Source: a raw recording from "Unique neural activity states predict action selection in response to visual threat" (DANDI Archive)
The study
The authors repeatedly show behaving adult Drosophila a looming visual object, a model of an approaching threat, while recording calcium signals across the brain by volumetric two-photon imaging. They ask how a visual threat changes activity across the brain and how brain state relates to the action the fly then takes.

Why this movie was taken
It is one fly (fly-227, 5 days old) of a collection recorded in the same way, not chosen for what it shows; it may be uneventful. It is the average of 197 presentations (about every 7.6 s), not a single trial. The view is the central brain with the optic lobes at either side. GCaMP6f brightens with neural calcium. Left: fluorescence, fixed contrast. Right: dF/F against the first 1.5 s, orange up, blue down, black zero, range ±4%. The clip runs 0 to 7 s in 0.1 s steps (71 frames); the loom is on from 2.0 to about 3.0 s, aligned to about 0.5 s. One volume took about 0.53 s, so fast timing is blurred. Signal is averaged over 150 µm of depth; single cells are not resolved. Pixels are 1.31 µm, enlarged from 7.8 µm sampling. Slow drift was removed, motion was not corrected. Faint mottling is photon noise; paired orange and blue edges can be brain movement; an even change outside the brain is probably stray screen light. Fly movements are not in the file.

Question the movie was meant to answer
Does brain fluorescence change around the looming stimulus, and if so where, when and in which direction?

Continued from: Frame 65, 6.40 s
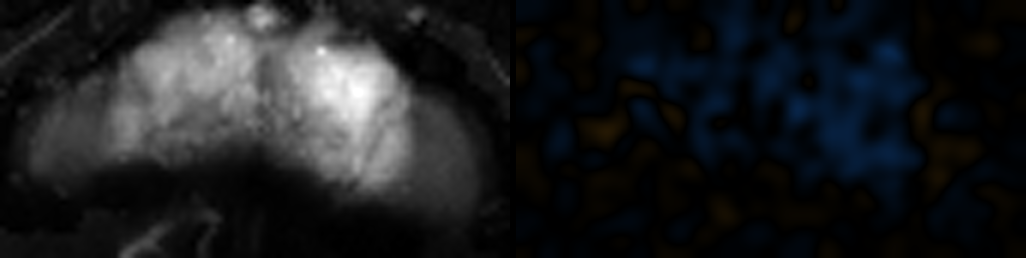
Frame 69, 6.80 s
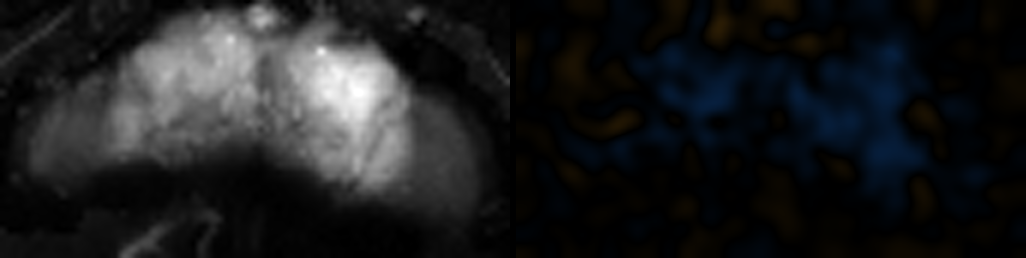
The central brain's calcium dip may be starting to recover about 3.8 s after the nominal loom ends. In the brighter hemisphere the low fills in slightly until 6.6 s, then becomes shallower and recedes from its dorsal and ventral margins, where weak high spots appear. In the dimmer hemisphere low signal instead gathers dorsomedially, so the two sides do not recover together.

If the looms keep their roughly 7.6 s rhythm, 0 s in this clip corresponds to about 7.6 s, when only a slight low remained in the brighter hemisphere. The dip must therefore nearly clear within the next 0.8 s, and this shallowing fits. That join holds equally for a loom effect and for slow fluctuation left in the average, so it cannot tell them apart. Reduced ongoing activity returning to rest could produce the change, but it spans less than one volume. The new dorsal high beside the low also keeps tissue movement possible.

The faint high patches near both optic lobe borders stay small and do not build, so the visual pathway remains without a renewed response.

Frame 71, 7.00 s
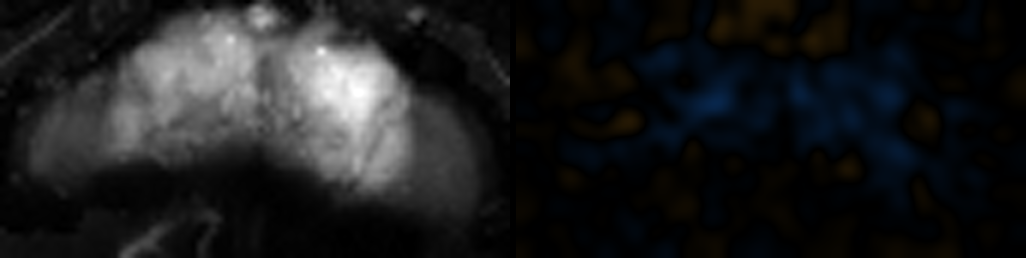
The brighter hemisphere's central brain continues its slow return towards baseline about 4 s after the nominal loom ends, while the dimmer hemisphere has not recovered. In the brighter one the dip grows shallower and breaks into separate spots, extending the trend seen at 6.80 s. In the dimmer one it stays centred near its medial neuropil and hardly weakens. A weak high along the dorsal edge near the midline grows at the same time, so slight tissue displacement may contribute to both signs.

The movie ends before the dip clears, so its link to the loom cycle remains unproven: reduced ongoing activity, slow drift and movement all remain possible.

The visual pathway shows no second response; its border patches stay small. The one secure loom-related event is therefore the brief lateral excitation, stronger in the dimmer hemisphere, which peaked near 3.1 s and was largely gone by 3.7 s.

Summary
In flies, optic lobe neurons detect expanding objects and send axons to optic glomeruli in the lateral central brain [PMC5293491], where LPLC2 and LC4 drive the giant fibre escape neuron [PMC12350164]. Here that route stays near baseline until the loom is well under way, with only weak, slow wander up to about 2.5 s. Small patches in the dimmer hemisphere at 2.6 s grow by 2.8 s into a band from optic lobe to lateral central brain. Its three foci strengthen in place and peak together near 3.1 s, at about 9.5% in the optic lobe and its border and 6.5% in the lateral central brain. The other hemisphere peaks in step but more weakly, about 3% at the matching border and 1.4% medial to it; its optic lobe does not respond. Calcium then falls on both sides and is nearly cleared by 3.7 s, except for a lateral central brain remnant lasting to about 4.2 s. This suits visual projection neurons and their targets firing late in the expansion, with timing blurred by GCaMP6f and averaging. From about 4.4 s the central brain sits slightly below baseline, shifting in place and only partly recovering by 7.0 s.

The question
Yes: fluorescence rises around the loom, and the movie answers this clearly for the visual pathway. The increase lies in the optic lobe, its border and the lateral central brain of the dimmer hemisphere, with a weaker counterpart in the opposite border and lateral central brain. It emerges at 2.6 to 2.8 s, passes half-peak at about 2.8 s, peaks at 3.1 s, is at half again by 3.4 s and is largely gone by 3.7 s. Four other flies recorded the same way also respond laterally on both sides around 3 s. The answer is only partial for decreases. An even dip, deepest at 3.0 s, also lies outside the brain in every fly, so stray light explains much of it. A strip by the dorsal midline falls further, nearly 2%, but it wandered before the loom and fell again at 5 s. The later central dip (5.0 and 7.0 s) is weak. Exact onset, cell identity and link to action remain unresolved.

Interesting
1. The response is strongly lopsided. Three of four other flies are also stronger on the same pictured side, which hints at a loom favouring one eye, though pictures may be mirrored and the dimmer side's low resting signal inflates its percentage. The asymmetry is fairly certain, its cause is not. Looms presented from mirrored positions in the same fly would separate these.

2. The lateral central brain keeps about 40% of its peak at 3.5 s, against 30% in the optic lobe and 20% at the border. Visual terminals or glomerular targets may hold threat signals longer than their inputs. Confidence is low to moderate, because depth sampling and a brain shift of up to 0.2 µm near 4.0 s could mimic this. Faster imaging of LPLC2 or LC4 and their targets separately, with a calcium-insensitive reference, would test it.

3. The central brain dips after the response, across both hemispheres by 6.4 s. It behaves as a fall in brightness rather than a shift, so lower arousal or less walking could explain it. Confidence is low: the dip is about half a percent and uneven, and none of four other flies shows one as deep at 6.5 s. Longer, randomised intervals, no-loom trials, motion correction and sorting by walking would show whether the loom or behaviour causes it.

